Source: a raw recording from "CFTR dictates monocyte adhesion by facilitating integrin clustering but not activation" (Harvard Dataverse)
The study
The authors ask whether and how CFTR, the channel mutated in cystic fibrosis, affects monocyte adhesion and the integrins involved. Flow-chamber recordings were made on three days, with or without the chemokine CCL2 and with 0, 10 or 50 µM CFTR inhibitor.

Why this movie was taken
It is one of many routine fields, from 8 September 2022: no CCL2 (inferred from the folder label), 50 µM inhibitor (compound and timing not recorded). 'Adherence' is the assay name, not a description of each cell. The monocytes' source is not recorded; the paper describes a chamber coated with P-selectin and ICAM-1. Greyscale is transmitted light with DIC-like relief; nothing is labelled, so integrins cannot be seen. Dark bands at top or bottom appear to be channel walls. Flow is inferred to run right to left; shear stress and time since perfusion began are unknown. 30 raw frames, 0.1 s apart (inferred), 0 to 2.9 s; 512 x 512 px, about 0.97 µm per pixel (inferred). Fixed contrast, no registration. Cell density differs between fields, and the clip is very short.

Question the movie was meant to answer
How do monocytes treated with CFTR inhibitor, without CCL2, behave on the coated surface under flow?

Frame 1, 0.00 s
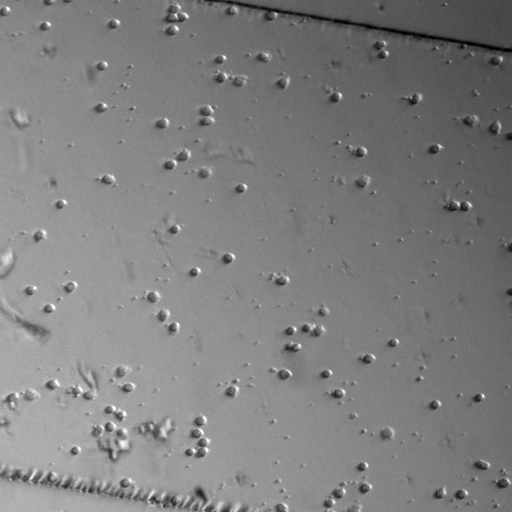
Monocytes in this chamber are being asked to hold onto an artificial vessel wall of P-selectin and ICAM-1 while fluid drags them downstream. Normally, PSGL-1 on their microvilli forms brief bonds with P-selectin, so the cells tether and roll. The β2 integrins LFA-1 and Mac-1 can then bind ICAM-1 and stop them, and in other work chemokines such as CCL2, through CCR2, speed that step by switching integrins to high affinity. Here CCL2 is apparently absent and CFTR is inhibited, so the movie probes whether monocytes grip the coating without that chemokine cue.

About a hundred cells, singly and in small groups, already lie at or near the surface, so accumulation began before recording. Most are compact and round, roughly 10–13 µm across, as expected of cells that are rolling, freshly caught, or arrested but not yet spread. A minority are broader and paler with ruffled edges, or drawn to a point, suggesting that some have begun to spread or deform. Much smaller bodies, perhaps platelets or cell fragments, dot the surface and cluster beside many monocytes. One frame cannot separate rolling from firm arrest, nor attribute either to the inhibitor; displacement over the next seconds will distinguish the two behaviours.

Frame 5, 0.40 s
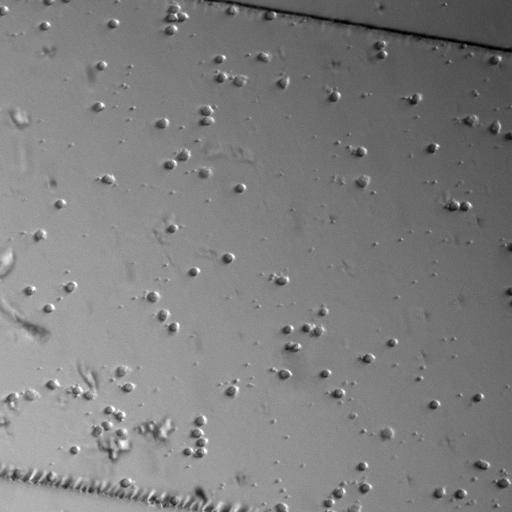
Two populations now separate: some monocytes are rolling, while most hold their place against the flow. Several compact, round cells, mostly single, creep about 2–3 µm downstream, roughly 5–7 µm/s, in the inferred flow direction, while the small bodies on the surface stay put, so neither stage drift nor a focus shift explains it. Other round cells slip a micrometre or less, and the broader, ruffled or pointed cells do not measurably move, which fits firmer attachment.

The motion is jerky. One cell beside the large aggregate stays still for 0.3 s, then steps about 3 µm within 0.1 s; another moves early and then slows. This stick-and-slip is what is expected when a few PSGL-1–P-selectin bonds carry a cell until the rearmost break and new ones form ahead. Stationary cells may be held by β2 integrins on ICAM-1, but 0.4 s cannot distinguish arrest from a long pause, and the inhibitor's contribution needs the untreated fields.

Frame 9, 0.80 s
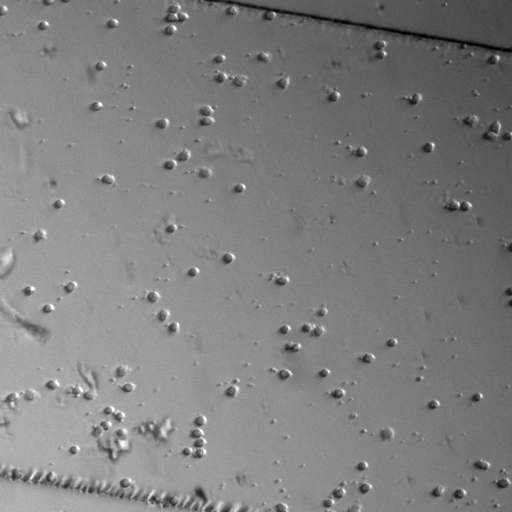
A monocyte has just been braked beside the pointed cell near the upstream end of the field. At 0.5 s it is only a smear there, probably because it is moving fast; by 0.6 s it is sharp and has slowed abruptly, and by 0.8 s it has only crept a few micrometres. Selectin bonds form quickly enough for such a tether, and no CCL2 appears to be needed. The cell may have been captured from the flow, but it appears within about 20 µm of the upstream edge of view, where another cell shifts about 2 µm at the same moment, so it could instead be an attached cell that slipped in from just outside. P-selectin on the coating could have caught it, or the pointed cell, which it touches, could have helped through PSGL-1–L-selectin binding or slowed local flow. The newcomer looks oblong, which could reflect drag on a fresh tether.

Rolling continues downstream: one single round cell near the newcomer covers about 4 µm in 0.4 s, others 2–3 µm, while spread cells and most clustered cells hold. The newcomer's slow creep shows that it has been caught, not integrin-mediated arrest.

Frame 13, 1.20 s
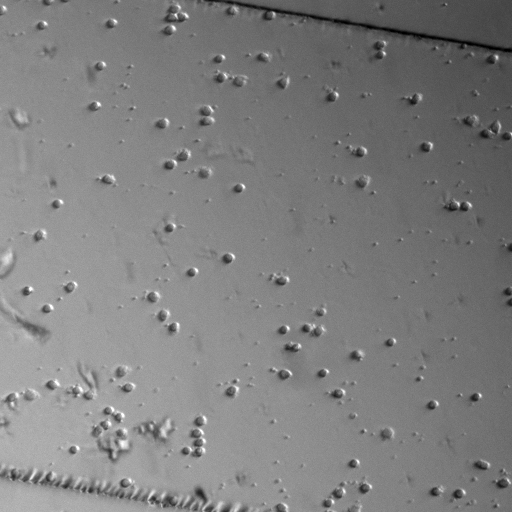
Two monocytes briefly lose their grip and are caught again, so stick-and-slip here can span much of a cell diameter. One compact cell near the lower wall holds through 0.9 s, then jumps about 8 µm downstream. At 1.0 s it shows as a double image because it moved within the exposure, and by 1.1 s it is nearly still. Its last load-bearing bonds probably broke together and new PSGL-1–P-selectin bonds formed within about 0.1 s. In other work, neutrophils rolling on P-selectin made similar forward jumps when a single membrane tether broke (PMC4928115).

The other, a cell with small bodies at its downstream edge, is nearly stationary until 1.0 s, then travels about 11 µm in 0.2 s and is still moving. Its outline changes and blurs as it goes, suggesting that it pivots or rolls over those bodies. So a still, round cell is not necessarily arrested.

The newcomer creeps another 2–3 µm and looks rounder, but its rear is still in contact with the pointed cell. Other single cells roll 1–2 µm, while spread cells hold. At 1.1 s an unbound cell or particle crosses the field as a faint streak parallel to the walls, covering over 400 µm in one frame, about 4 mm/s: material is still passing without binding.

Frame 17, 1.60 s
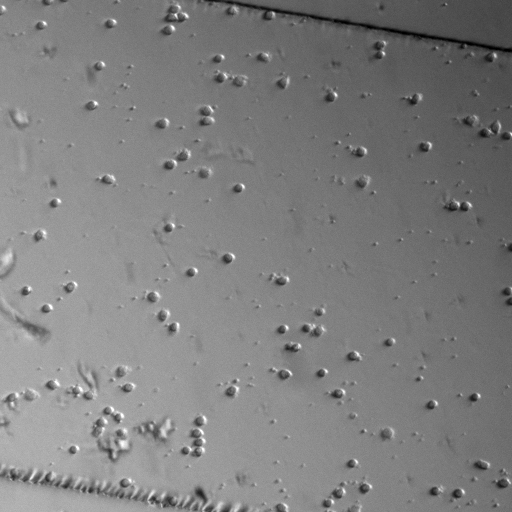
The pivoting monocyte has been caught again after about 14 µm, roughly one cell diameter. It covers another 3 µm by 1.3 s, then barely moves, and its outline sharpens. The small body that lay ahead of it has kept nearly the same place on the coating and now touches its upstream edge, so the cell passed over the body rather than carrying it along. A second fine speck now shows just behind the cell, as expected if a thin trailing tether or membrane fragment stays anchored there. Fresh selectin bonds are the simplest brake, with the body perhaps acting as an anchor. A 0.3 s halt does not prove β2-integrin arrest.

Membership of a group does not guarantee firm adhesion either: one round cell beside the large aggregate slides 4–5 µm past its neighbour, while the cells around it hold. The newcomer advances less than 2 µm, slower than before, and its rear is drawn out toward the pointed cell, so a link between them may be helping to hold it. A few other single cells roll 2–3 µm, and many creep about 1 µm; spread cells still hold. No further cell-diameter jump is evident, so cells are slipping and recovering without obvious detachment.

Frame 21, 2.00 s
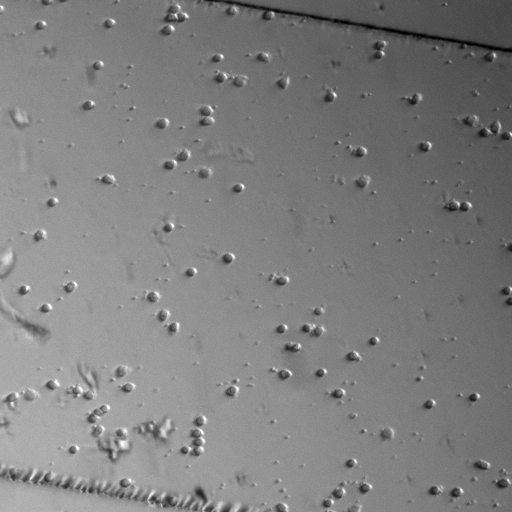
Individual monocytes still lose their grip and are recaptured within a fraction of a second, even in a crowd. One isolated round cell jumps about 12 µm, roughly a cell diameter, by 1.7 s, then creeps only 2–3 µm more by 2.0 s. That fits near-simultaneous failure of its few selectin bonds, followed by new bonds on the P-selectin coating.

The group beside the large aggregate rearranges. Its lead cell moves about 9 µm, while an upstream cell slips, mostly between 1.8 and 1.9 s, and slides about 20 µm past its neighbour into the gap ahead, blurring on the way. Before the slip a small body bridged that cell and the same neighbour; at 2.0 s a thin band still seems to join the two, and the neighbour has been pulled about 3 µm downstream. The three end as a tight chain. The simplest reading is that a link between the two cells, such as a membrane tether or PSGL-1–L-selectin bonds, helped brake the slip, although blocking by the lead cell or the coating could have contributed.

The newcomer advances only about 1 µm, continuing its slowdown, consistent with bond accumulation though not proof of integrin arrest. Other single cells roll 2–3 µm; spread cells hold.

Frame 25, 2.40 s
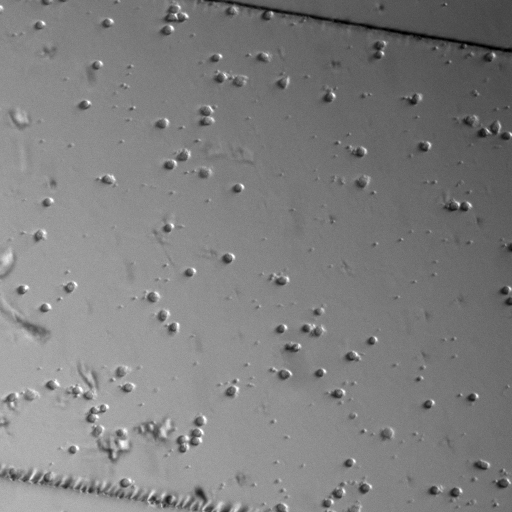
Adhesion inside a packed group is still being renegotiated bond by bond. In the five-cell stack upstream of the large aggregate, the lowest cell blurs and slips at about 2.1–2.2 s, swings about 15 µm obliquely between its two neighbours, and by 2.3 s has halted against the lead cell. The lead cell and the cell above can be followed throughout and move only 2–3 µm. Such sideways travel probably reflects steering by contact or locally deflected flow, because drag alone should push mainly downstream. The two upper cells hold, and all five remain, so bonds failed locally and formed again without visible loss from the surface.

In the chain formed earlier, the middle cell nudges about 3 µm downstream while the cell behind it stays, and a thin strand, now plain between them, is drawn out as they part. That looks like a load-bearing tether between monocytes, although nothing here identifies its molecules. Single round cells roll 3–4 µm at most, many only about 1 µm. The newcomer gains 1 µm or less: its slow creep persists, still short of proven arrest. Spread cells do not measurably move. At 2.2–2.4 s fast streaks again cross the field in the flow direction, so unbound cells or particles are still passing.

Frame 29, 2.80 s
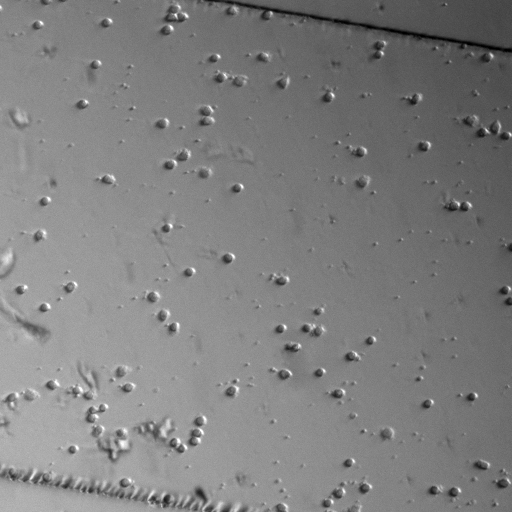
The cell that stopped against its neighbour has broken loose again, so contact did not amount to firm adhesion. It holds at 2.4 s, blurs at 2.5 s and travels about 6 µm downstream by 2.6 s, then creeps only another 2 µm, ending beside a smaller clump that lies between the stack and the large aggregate. Its nearest neighbour follows by about 2 µm, while the three cells upstream hold, so the five-cell stack has opened into a pair and a trio. The rapid slip and slowdown again suggest local failure and re-formation of selectin bonds; the clump or the remaining contact with its neighbour might have helped.

Elsewhere, single round cells roll up to about 3 µm, the newcomer advances about 1 µm, and spread cells hold. The strand in the earlier chain stays unbroken and its two cells keep their spacing. With CFTR inhibited and no added CCL2, monocytes can therefore roll, slip and be caught again within a fraction of a second. Whether the stationary cells use integrins, or the inhibitor alters any of this, requires longer recordings and matched untreated fields.

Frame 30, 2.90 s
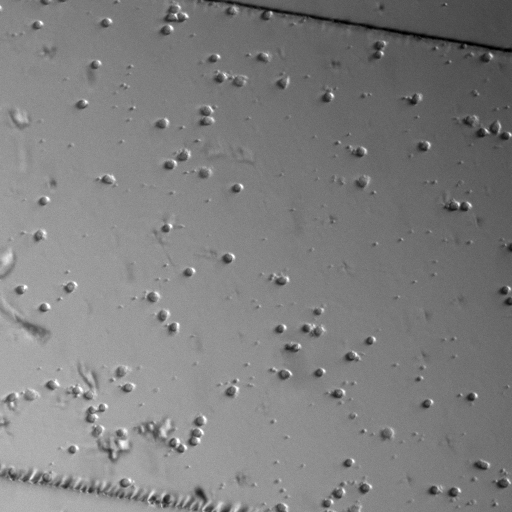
The monocytes stay attached through this final 0.1 s, with no new capture, large slip or loss evident. A few single round cells, including one near the downstream end of the field, shift by roughly 1 µm or less with the flow. That is near the limit of what can be measured, but it fits the slow creep of cells whose selectin bonds keep breaking and re-forming. The pair beside the large aggregate and the trio upstream of it remain separate, without another marked slip, and the spread cells hold.

This quiet interval is only a pause between slips: cells still for longer than this earlier in the clip later broke loose. The recording therefore ends with a population that is retained but not proven arrested. Neither β2-integrin engagement nor an effect of CFTR inhibition can be inferred from it alone.

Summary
PSGL-1 on monocytes binds P-selectin quickly but briefly, supporting capture and rolling. β2 integrins on ICAM-1 can then arrest the cells, usually after chemokine activation. This chamber held about a hundred monocytes at 0 s. Over 2.9 s most stayed in place, including all the spread or pointed cells, while some forty, mostly compact and round, crept, rolled or slipped more than 2 µm downstream, roughly parallel to the channel walls. The steadiest roller covered nearly 20 µm, about 6–7 µm/s. Unbound cells or particles passed as streaks at about 4 mm/s, several hundred times faster.

Movement was often jerky. Cells slipped about a diameter and were caught again at 0.9–1.1 s, 1.0–1.3 s and 1.6–1.7 s, as expected when a few load-bearing bonds fail and new ones form. One monocyte entered at the upstream edge and was braked beside a pointed cell at 0.5–0.6 s, then slowed to a creep. Groups also rearranged at 1.8–1.9 s, 2.1–2.3 s and 2.4–2.6 s, so contact did not secure every member. After the first of these, a thin strand joined the slipped cell to its upstream neighbour and lengthened without breaking. No clear detachment into the flow was seen.

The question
Partly answered. With CFTR inhibitor and apparently no CCL2, monocytes on this surface can roll (0.0 to 2.9 s), slip and be recaptured (0.9–1.7 s), and remain attached while most barely move; capture straight from the flow (0.5–0.8 s) is possible but not certain. The nearly unchanged positions of spread cells and some round cells between 0.0 and 2.9 s fit firm adhesion, but 2.9 s cannot separate arrest from a long pause, since some still cells later slipped. In a longer field at the same dose, about nine in ten isolated cells that were still for the first 2.9 s kept their place to 17.9 s, so many such cells are probably arrested. Two untreated fields from the same day also mix still and rolling cells, so the mixture is not peculiar to the inhibitor. Bond types are inferred, because no molecule is labelled. The movie cannot show whether the inhibitor changed adhesion or integrin activity. That needs many matched 0, 10 and 50 µM fields, with and without CCL2, known shear and longer tracking.

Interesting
1. Small bodies often sit just downstream of stationary monocytes, many with uneven outlines, whereas isolated rollers are mostly smooth and bare. They could be platelets, shed membrane, or material on slings, the tethers that rolling neutrophils swing ahead. One body kept its place while a cell passed over it (1.0–1.3 s), so at least some are fixed to the coating. The downstream bias is modest and its cause uncertain. Label CD41 and monocyte membrane, and compare platelet-depleted samples.

2. Groups rearrange in bursts (1.8–2.6 s), and slipping cells often stop against neighbours. In one case a strand links the two cells (2.0–2.9 s), so a membrane tether or PSGL-1–L-selectin bonds may carry load; blocking or slowed local flow could also brake them. I am confident of the rearrangements and the strand, but not of its molecules. Use faster imaging, a membrane label, L-selectin or PSGL-1 blockade, and lower cell density.

3. Round cells differ widely: some roll steadily while others never measurably move. They may differ in monocyte subset, integrin state, or time since capture. The difference is clear, though 2.9 s may exaggerate it. Track for minutes with CD14/CD16 labels and an antibody to high-affinity β2 integrin, then add β2 blockade. Image integrin clustering too: CFTR-deficient monocytes are reported to cluster integrins poorly despite normal activation (PMC13685610), which an activation antibody alone would miss.

